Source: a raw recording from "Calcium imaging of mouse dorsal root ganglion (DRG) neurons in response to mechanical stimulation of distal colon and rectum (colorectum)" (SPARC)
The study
The authors remove mouse colorectum with its spinal nerves and dorsal root ganglia (DRGs, T12 to S1), keep them in 32–34°C Krebs solution, and image the ganglia during mechanical, then chemical, stimulation of the colorectum, to characterise responsive neurons and map where they lie.

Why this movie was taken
It is one of many recordings collected across mice, ganglia and stimuli; nobody chose it for what it shows. It films the L1 DRG of a male, 22.8 weeks, zymosan group (not explained in the record). VGLUT2 sensory neurons express GCaMP6f (brighter when calcium rises); widefield. The file name suggests graded distension, 15 to 60 mmHg; onset times are not recorded. Only a small share of a ganglion's neurons serve the colon. Top: fluorescence, reduced in size. Bottom: same field, aligned, showing each spot's rise over baseline relative to its surroundings (black none, white 4%), lightly smoothed; field-wide changes are hidden, and focus shifts, movement or debris can light it up. Rings or crescents are probably dust. 175 frames, about 35 s (timed from other recordings), one in 12 kept, so brief events can be missed. Scale not recorded.

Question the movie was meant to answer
Do any neurons in this ganglion change their calcium signal during the recording, and if so where and when?

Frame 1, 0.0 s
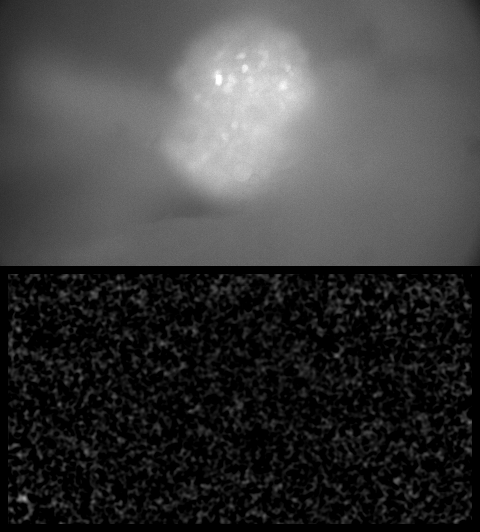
The L1 dorsal root ganglion houses the cell bodies of sensory neurons, each sending one axon branch out to the body and another into the spinal cord. VGLUT2 marks glutamatergic neurons, which include most DRG sensory neurons, and here they carry GCaMP6f. In the colon wall, stretch opens mechanosensitive channels in afferent endings. If the endings fire, spikes travel up the spinal nerve and can invade the soma, where voltage-gated channels admit calcium and GCaMP6f brightens, typically within a fraction of a second, then decays more slowly. Graded distension, if that is the stimulus here, would test which neurons are recruited and at what pressure; few L1 neurons should qualify, since most serve other targets.

At this moment the ganglion looks quiet. About a dozen compact somata stand out, mostly clustered in one half of the ganglion, over a haze probably from deeper or out-of-focus neurons. Their steady brightness cannot be read as firing: high GCaMP expression, raised resting calcium, damaged cells or simply lying in focus would all look alike. The rise-over-baseline map supports rest, with only fine speckle across the ganglion, no stronger than over surrounding tissue, and no soma-sized signal over the bright cells.

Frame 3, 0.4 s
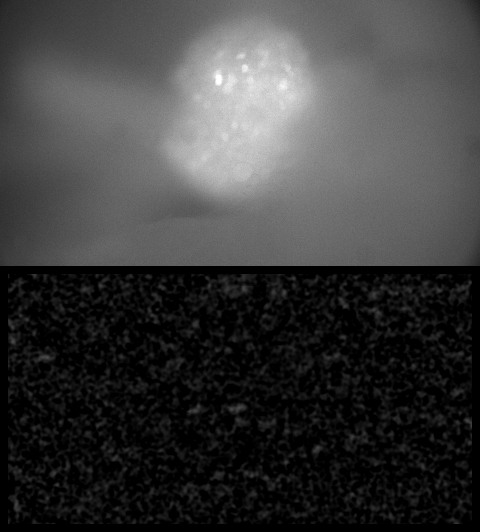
The ganglion's neurons remain at rest as far as this signal can show. No soma brightens convincingly: the same cells keep the same relative intensities, and the rise-over-baseline map stays close to its speckle level. Two faint, flattened patches sit over the middle of the ganglion, just beyond the main cluster of bright somata, and they hold their place from 0.2 to 0.4 s. A small calcium rise in neurons there is possible, but a patch of similar strength lies outside the ganglion, so slight tissue movement or residual noise explains them equally well. They are worth following, because a firing neuron should grow into a compact, soma-sized signal and then decay over a second or so.

This silence says little about the colon's input, since distension may not have started and GCaMP6f in widefield can miss single spikes.

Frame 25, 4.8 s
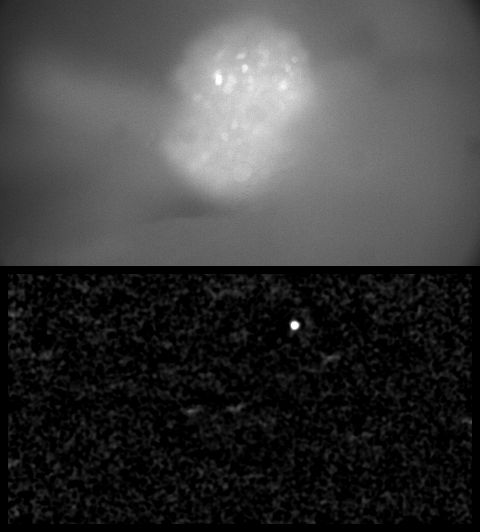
One neuron has now switched on: a soma near the ganglion's edge, beside the main bright cluster and barely distinguishable at 0.4 s, stands out as a compact cell by 4.8 s. Its calcium climbs from about 3.2 s and passes the map's 4% ceiling by 4.0 s; in the raw fluorescence it keeps climbing to about 8% over its surroundings at 4.6 to 4.8 s. A rise confined to one soma while the ganglion lies still fits spikes invading the cell body and opening calcium channels. The climb takes well over a second, so it probably reflects a train of spikes whose calcium entry summates; in lumbosacral DRG neurons such summation begins above about 0.5 Hz (PMC6513768). Two weaker rises at the same soma, near 1.2 s and again from about 2.8 s, suggest isolated spikes before the burst.

Colonic stretch could drive this cell, but without an onset time, spontaneous firing is equally possible. The two mid-ganglion patches have neither grown into somata nor decayed; they follow the lower rims of dust marks, making a neuronal response there unlikely.

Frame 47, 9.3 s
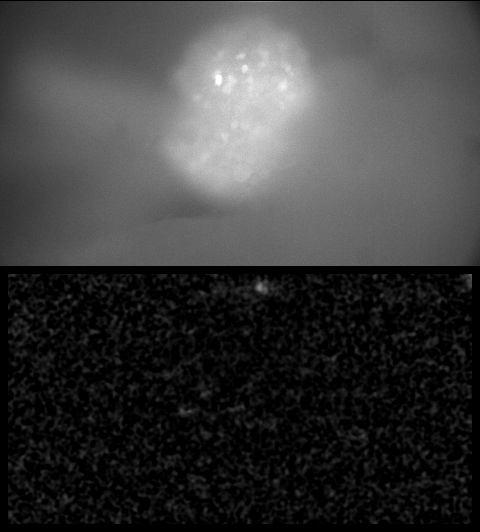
The first neuron has shut off: its calcium halves within about 0.5 s of 4.8 s and reaches baseline by about 6 s, the soma sinking back into the haze. Spikes probably stopped near 4.8 s, letting pumps and intracellular stores clear calcium; GCaMP6f in DRG somata usually recovers within 1 to 2 s (PMC6513768). The cell stays silent through 9.3 s. A slowly adapting afferent under held stretch would normally keep firing, so a rapidly adapting response, a brief stimulus or spontaneous activity fits better.

A second neuron has fired a brief, weak bout. A compact soma at the ganglion's waist rises within about 0.5 s from 8.2 s, peaks near 2% at 8.6 to 8.9 s and is nearly back by 9.3 s. This fast rise and slower fall is what a few spikes would produce, and movement does not explain it: the ganglion slid slightly at about 7.8 s, before the rise, and then stayed put through the whole transient. A spot at the ganglion's far margin has only just emerged from a diffuse patch at 9.3 s and is too new to judge. There is no sign of many neurons being recruited together.

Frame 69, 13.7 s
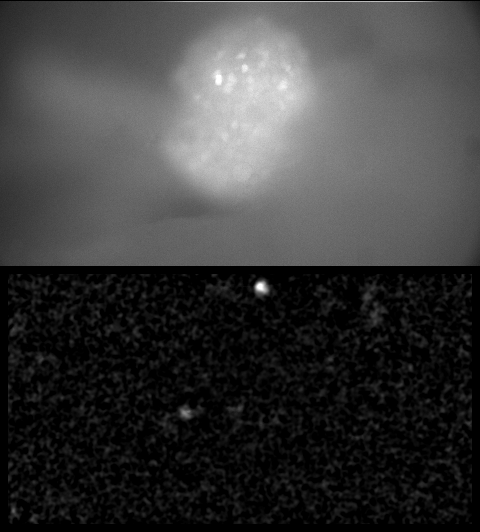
Two further neurons are loading calcium slowly. The spot at the ganglion's far margin has persisted, tightened to soma size and climbed over about 4 s to near the map's ceiling, roughly 4% over its surroundings, with a faint point now visible there in the raw fluorescence. Sustained or accelerating firing could do this if calcium enters faster than it is cleared, as in a slowly adapting afferent under rising or held stretch. In the ganglion's other half, beside one of the flattened patches, a weaker signal has also climbed since about 9 s and is rounder and soma-sized from about 12.3 s, so my earlier doubt about a neuron there was too firm; the partner patch stays faint.

The parallel, gradual climbs differ from the first neuron's abrupt burst. They could share a stimulus. Movement is a poor explanation, because the ganglion slid slightly, returned from about 10.5 to 12.3 s and slid again, while both signals kept climbing, and the sharpness of the surface detail did not measurably change. The first neuron stays silent, and the weak waist signal is gone by 10.1 s.

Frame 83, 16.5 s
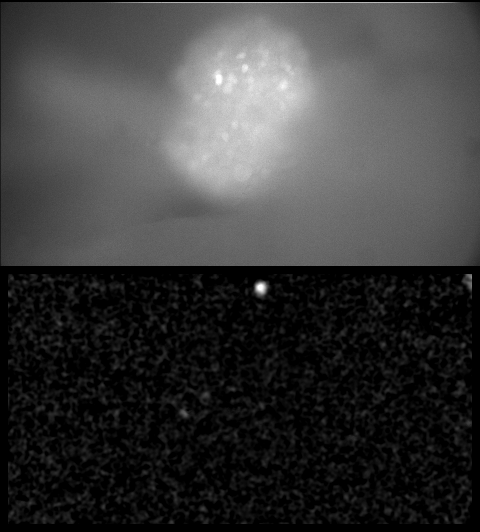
The neuron at the ganglion's far margin now holds a high calcium level, while the weaker one in the other half is losing its load. The marginal cell has passed from its slow climb into a plateau, staying compact and near the map's ceiling from 13.7 to 16.5 s. GCaMP6f would fall within a second or two without new calcium entry, as the first neuron's did, so this cell is probably still firing, as a slowly adapting afferent under held stretch or a tonically active neuron would.

The other cell peaks at about 2% near 14.3 s and has fallen by nearly half by 16.5 s. This decay comes while the marginal signal holds steady and the image is no sharper or softer, so firing that slows or stops in that cell is the better reading than focus. Two neighbours that climbed together now part, which argues against slow drift for both, though a displaced particle at the margin remains possible.

The waist neuron shows a faint new trace by 16.3 to 16.5 s. No wider recruitment is seen.

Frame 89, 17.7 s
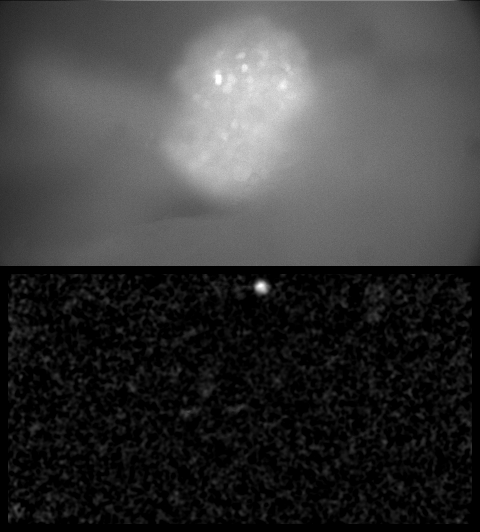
The neuron at the ganglion's far margin is the most strongly active cell. Its signal remains compact and close to the map's ceiling through 17.7 s, extending the plateau to about 4 s; it dips only slightly after 17 s. With no clear sign of the decay expected if calcium entry had stopped, continued firing remains the best reading, probably from a slowly adapting or tonically active afferent. A particle that has settled there is still not excluded.

The weaker neuron in the other half has all but cleared its calcium: by about 17 s it is within noise of baseline, roughly 3 s after its peak. What remains from 17.1 s is a faint, flattened streak, with a similar one nearby; these are the same dust rims seen early in the recording, reappearing as the ganglion slides back to its starting position, and they do not count against the neuron.

The waist neuron is weakly active again. Its soma brightens by about 1% near 16.7 s, sags, and is faintly present at 17.7 s, at the same place as its bout at 8.4 s. The first neuron stays silent.

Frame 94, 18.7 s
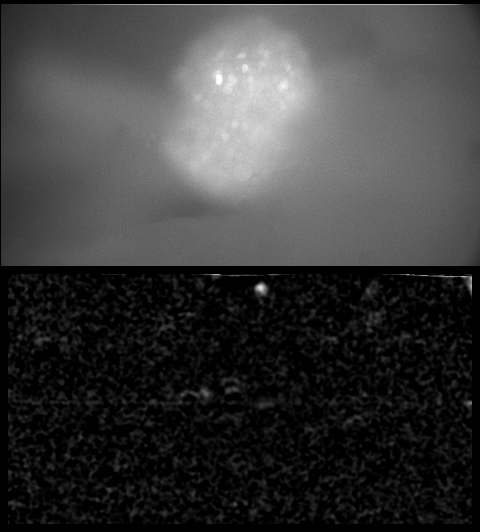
The waist neuron is firing again. Its compact, soma-sized signal strengthens from 17.9 s and reaches about 1.5% by 18.7 s, at the same place as its bout at 8.4 s. It is established while the ganglion lies in its starting position and keeps its level when the tissue jumps between 18.3 and 18.7 s, so the movement did not create it. The curved streaks that join it at 18.7 s, and the faint patches outside the ganglion, are different: they appear with the jump, as tissue sliding past fixed dust would produce. The same soma also fires repeatedly in a recording of this ganglion during mucosal shear flow, which supports a real neuron but makes it less likely to answer distension alone.

The neuron at the ganglion's far margin holds its calcium near the ceiling to about 18.1 s, then loses roughly a fifth by 18.7 s. A slowing spike train would let clearance outpace entry, but the preparation jumps at the same time, so this drop cannot yet be called decay. The first neuron remains silent.

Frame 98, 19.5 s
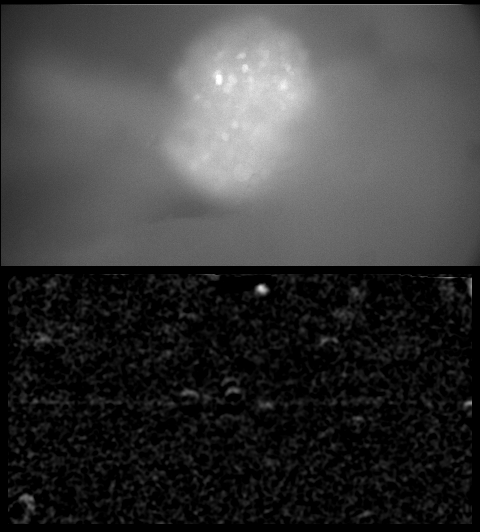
The neuron at the ganglion's far margin still holds a raised calcium level, but lower than before. After the drop at 18.7 s its signal stays compact at about 70% of the earlier plateau through 19.5 s and does not recover. If this is a soma, calcium entry has weakened and then balanced clearance again, most simply because firing slowed without stopping; part of the drop could come from the tissue jump. The spot travels with the tissue while the dust does not, so dust on the optics is excluded, though a particle stuck to the ganglion is not.

The waist neuron ends its bout: its signal is still near 1.5% at 18.9 to 19.1 s, then falls to the noise within about 0.4 s. The ganglion's position is nearly steady over that fall and the crescents around it persist, so the fading belongs to the cell, as expected when a short spike train ends. The crescents nearby and the similar ones outside the ganglion curve the same way, as dust staying put under displaced tissue would make them. No other neuron is convincingly recruited.

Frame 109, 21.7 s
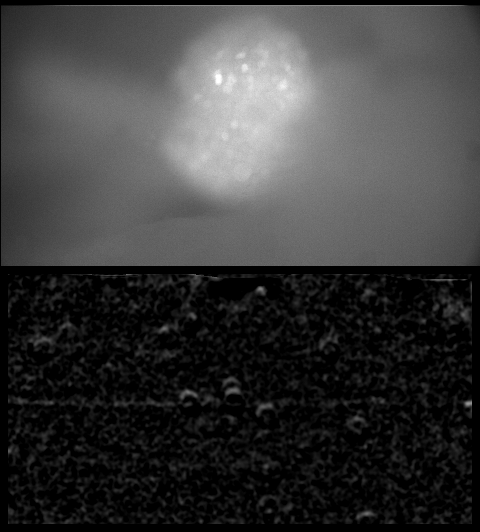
The neuron at the ganglion's far margin is losing its calcium signal. It stays at its lower level of about 3% to 20.3 s, then falls steadily and is roughly halved again, at about 1.7%, by 21.7 s, still compact. With the step down near 18.5 s, this gives a staged decline over about 3 s, as expected when calcium entry drops below clearance by pumps and stores. It is much slower than the first neuron's fall, which would fit firing that slows rather than stops abruptly, perhaps adaptation or easing stretch, but the pressure at this moment is unknown.

The decline modestly favours a living cell over a settled particle. The spot keeps its place in the tissue while the ganglion creeps further past the dust, which is why crescents and a ring both inside and outside the ganglion sharpen over the same interval; some loss through defocus cannot be excluded. The waist neuron may flicker weakly near 20.3 s, barely above noise. No new soma is recruited, and the first neuron remains silent.

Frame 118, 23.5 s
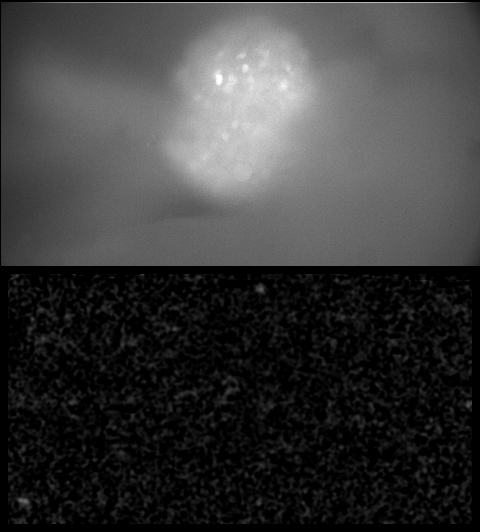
The marginal neuron's calcium keeps draining toward baseline but has not fully cleared. After 21.7 s its signal stays weak and compact, between about 1 and 1.5%, and it is still a faint soma-sized spot at 23.5 s, about 5 s after the decline began. That tail is longer than the first neuron's quick clearance. Residual low-rate firing could cause it, or slow release from mitochondria after several seconds of calcium loading; this signal cannot separate them.

The ganglion stays displaced through 23.3 s, then slides back abruptly, mostly within 0.2 s, having been held away for nearly 5 s. The crescents vanish together with that return, which supports dust seen against shifted tissue rather than firing. The marginal spot outlasts them, so that displacement does not explain it. A compact spot well outside the ganglion, where no DRG soma should lie, is also lit at 22.9 s; it has flickered there since the first second, so it says little about the marginal cell.

The first neuron stays silent, and no new soma is recruited.

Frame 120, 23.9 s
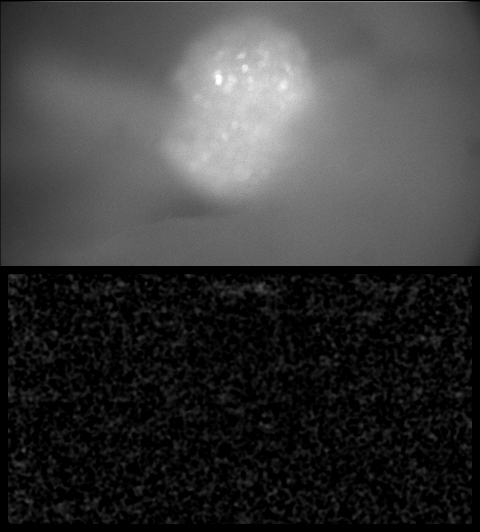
The marginal neuron's calcium has fallen almost to the level of its surroundings, so whatever kept it high has largely ended. The compact spot at 23.5 s loses its outline over 0.4 s and by 23.9 s, at about 0.5%, is only a slightly brighter knot in a diffuse band along the ganglion's far margin. A band like this, spanning many cells' width at the tissue edge, is not a soma filling with calcium. It fits the edge lying slightly out of register just after the ganglion slid back. The end of the decay therefore cannot be timed closely, and the slow tail I attributed to low-rate firing or mitochondrial release should be held loosely.

The compact spot outside the ganglion also fades away by 23.9 s, as it has repeatedly before, showing that non-neuronal spots can come and go here.

The first neuron stays silent and no other soma is recruited, so the ganglion is close to rest.

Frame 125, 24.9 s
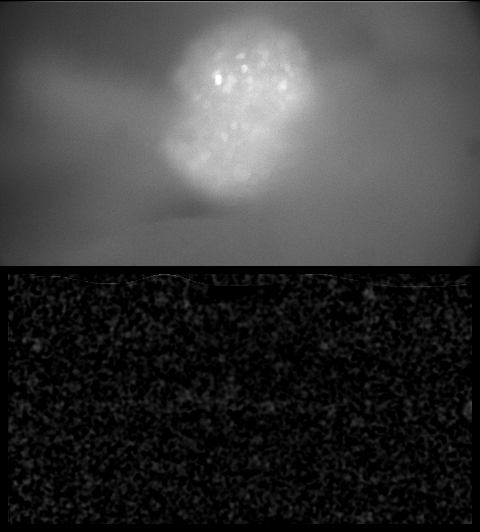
The ganglion is back at rest, with the marginal neuron's calcium at or near baseline. A weak knot at the far margin lingers through 24.1 and 24.3 s, then blends into the diffuse band and is barely above the speckle by 24.7 s. If this was a soma, pumps and stores have now removed nearly all the calcium it loaded, and nothing suggests renewed firing. Its apparent absence at 24.9 s is not further decay, because the map is blanked over that margin by its smoothing in time; the raw fluorescence still shows the margin in place, with no bright point.

The faint, broad patches that appear across the ganglion's middle by 24.9 s are barely above the speckle and lack soma shape, so recruitment of several neurons is unlikely. A small spot far outside the ganglion also comes and goes by 24.5 s. The first neuron stays silent.

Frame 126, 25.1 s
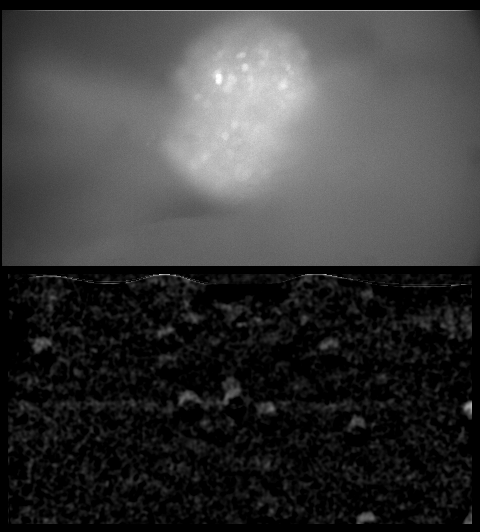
The ganglion is being displaced rather than activated, and no neuron can be said to have fired. Within 0.2 s it slides by about a soma's width, further than at 18.7 s, and several arched or blunt patches emerge together around its middle, where three could pass for somata. Similar patches appear at the same moment well outside the ganglion, where no DRG cell bodies should lie, and many carry a dark area on the same side. Calcium entering separate neurons would not produce such matched pairs across non-neuronal tissue, whereas tissue sliding past fixed dust would.

The bright somata keep their relative intensities, and the first neuron shows no renewed rise. The map is blanked at the marginal neuron's site, but the raw fluorescence shows no bright point there. In another distension recording of this ganglion the tissue jumps at the same times, and in its shear-flow recordings the movement is smaller and differently timed. That points to the distension itself, probably a pressure step pulling on the attached nerves, rather than chance bath flow; the pressure is not recorded here. A weak response could be hidden beneath the movement.

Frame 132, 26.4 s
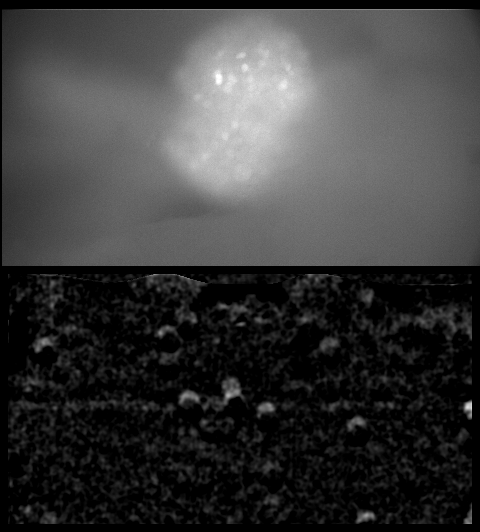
The ganglion is held in its displaced position, and no new neuron can be shown to fire. The shift arrived quickly, by 25.1 s, and has then stayed nearly constant for over a second: the arched patches sharpen slightly but keep their places, and those over the ganglion and those over surrounding tissue still curve the same way above matching dark areas. Separate neurons responding to an input would be expected to rise and decay on their own schedules, so this shared, steady pattern strengthens the reading of displaced tissue under fixed dust. A sustained pull through the attached nerves during a held distension is the likeliest cause, but the movie does not record pressure.

The rounder patch at mid-ganglion is the most soma-like, but it merges with a crescent and tracks the others. Once the fixed dust pattern is allowed for, no calcium rise above noise remains there. A thin streak beside one bright soma fits slight misalignment. The first neuron stays silent. The map is still blanked at the marginal neuron's site, though the raw fluorescence shows no bright point there.

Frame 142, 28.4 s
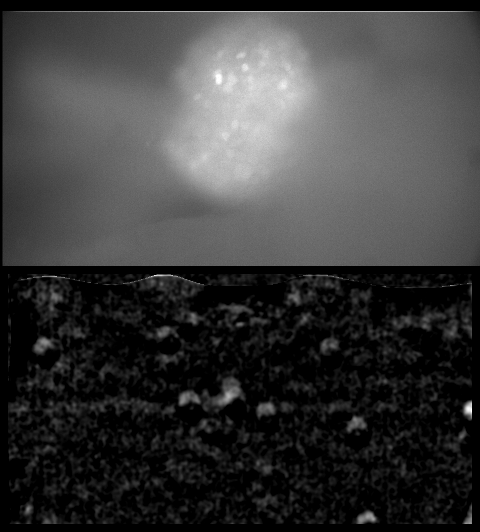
A mid-ganglion neuron is probably beginning to load calcium while the ganglion stays displaced. The arched patches over the ganglion and surrounding tissue keep their places from 26.4 to 28.4 s as the tissue creeps only slightly further, yet one signal changes by itself: the lower side of the mid-ganglion patch strengthens and, by 28.4 s, extends into an oblique band. Allowing for the fixed dust pattern, a soma-sized spot there climbs from near baseline to about 1.2%, while the crescents elsewhere gain nothing comparable. Slow, low-rate firing during held stretch could do this, but spontaneous firing could too. The band shape arises because the cell lies against a dust mark, and the small size of the rise means its onset is uncertain. Two moderately bright somata nearby do not brighten.

The waist neuron may flicker again near 28.2 s, only just above noise. A hold of more than 3 s fits sustained tension better than a brief tug.

The first neuron stays silent. The marginal neuron's site is still blanked in the map, with no bright point in the raw fluorescence.

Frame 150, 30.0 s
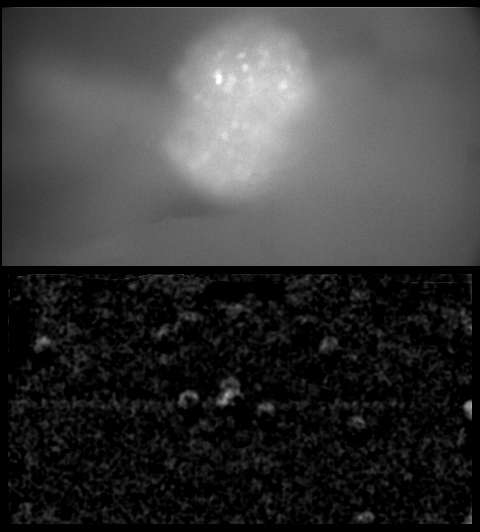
The mid-ganglion neuron has kept loading calcium and holds it as the ganglion begins to slide back. The displaced position holds through 29.8 s, nearly 5 s in all, matching the 5 s distension steps used in similar preparations (PMC6513768). By 30.0 s the arched patches inside and outside the ganglion thin together and their dark partners shrink. A partial return this abrupt, like the onset, is what a pull through the nerves easing at the end of a pressure step would produce, though pressure is not recorded.

The mid-ganglion candidate looks weaker in the map at 30.0 s, where its oblique band breaks into a faint ring and a small knot. The ring belongs to the dust. The knot is the cell: allowing for the dust, its signal rises to about 1.7% by 29.6 s and does not fall with the return. A calcium load that stays while the tissue moves back favours a neuron, probably firing at a low rate, over misalignment.

The bright somata keep their relative intensities and the first neuron stays silent. The marginal neuron's site is largely blanked in the map, with no bright point in the raw fluorescence.

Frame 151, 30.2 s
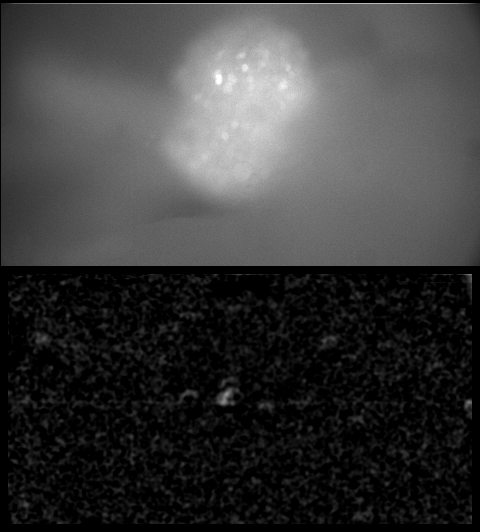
The mid-ganglion neuron keeps its calcium while the ganglion slides back toward its original position. Within 0.2 s the marks over surrounding tissue drop to faint traces and the neighbouring ring thins to an arc, as expected when tissue realigns under fixed dust. The mid-ganglion knot instead keeps nearly its previous strength, about 1.6% once dust is allowed for, and becomes slightly more compact. A signal that ignores the movement is best explained by a soma still admitting calcium, since GCaMP6f in DRG somata usually recovers within 1 to 2 s (PMC6513768).

The knot still has an arc above it and a dark notch beside it, which are leftovers of the dust mark the cell lies against. The two moderately bright somata nearby do not brighten, so the active cell is a dimmer neighbour. Because the signal outlasts the displacement so far, it is not simply the mark of a held pull, but afterdischarge from a stretched afferent and spontaneous firing remain open.

The first neuron stays silent. The far margin is becoming visible again and shows no compact signal, though part of it remains dark.

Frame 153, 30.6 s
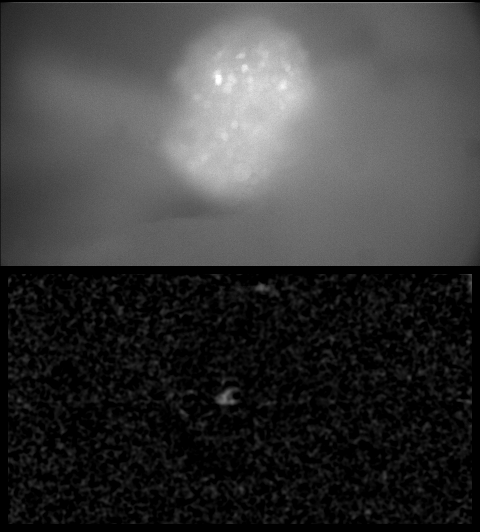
The ganglion has almost finished sliding back, and the mid-ganglion neuron still holds a modest calcium load. The marks over surrounding tissue fade into the speckle by 30.6 s. The knot persists, slightly weaker, and opens into a crescent around a dark centre. That shape comes from the dust mark beside it, because the tissue has not yet fully returned; with the dust allowed for, a soma-sized spot of about 1.4% remains. The same small offset from about 12 to 16 s produced no such signal here, so leftover misalignment is a poor explanation and continued low-rate firing a better one. The adjacent bright somata still do not brighten.

At the far margin, no longer blanked, a small spot emerges faintly at 30.4 s and strengthens by 30.6 s, at or near the marginal neuron's site. That cell may be firing again after about 6 s of low or hidden signal. A particle or the ganglion's edge coming back into register would look the same, since the spot appears just as the tissue realigns. Several seconds of compact signal, followed by decay in still tissue, would favour firing. The first neuron stays silent.

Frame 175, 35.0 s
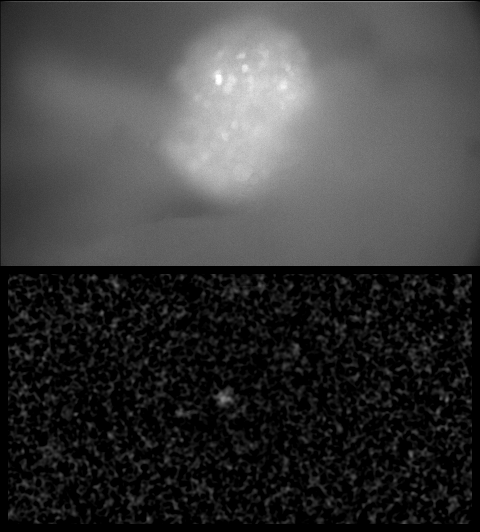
A mid-ganglion neuron holds a modest calcium load to the end of the recording. The knot is compact and soma-sized by 31.4 s and persists at about 1.5 to 2% to 35.0 s, in tissue that has almost stopped moving, so leftover offset against dust no longer explains it well. Sustained low-rate firing could keep it there. It outlasts the large displacement by 5 s, so it is not simply following a held pull; afterdischarge or spontaneous firing could both do this.

Beside it, the waist neuron fires another bout. What looks like a second half of the knot is a separate soma, at the same place as the bouts at 8.4 s and 16 to 19 s: it rises from 32.4 s, reaches nearly 2% near 33.0 s and fades by about 34 s. Three bouts at irregular intervals, the last while the ganglion lies quiet, look like spontaneous bursting more than a response to one stimulus.

The marginal neuron has not resumed its plateau: its weak spot fluctuates and is lost in the stronger speckle by 35.0 s. Diffuse patches outside the ganglion come and go. The first neuron's burst near 4 to 5 s remains the strongest response. No broad recruitment appears.

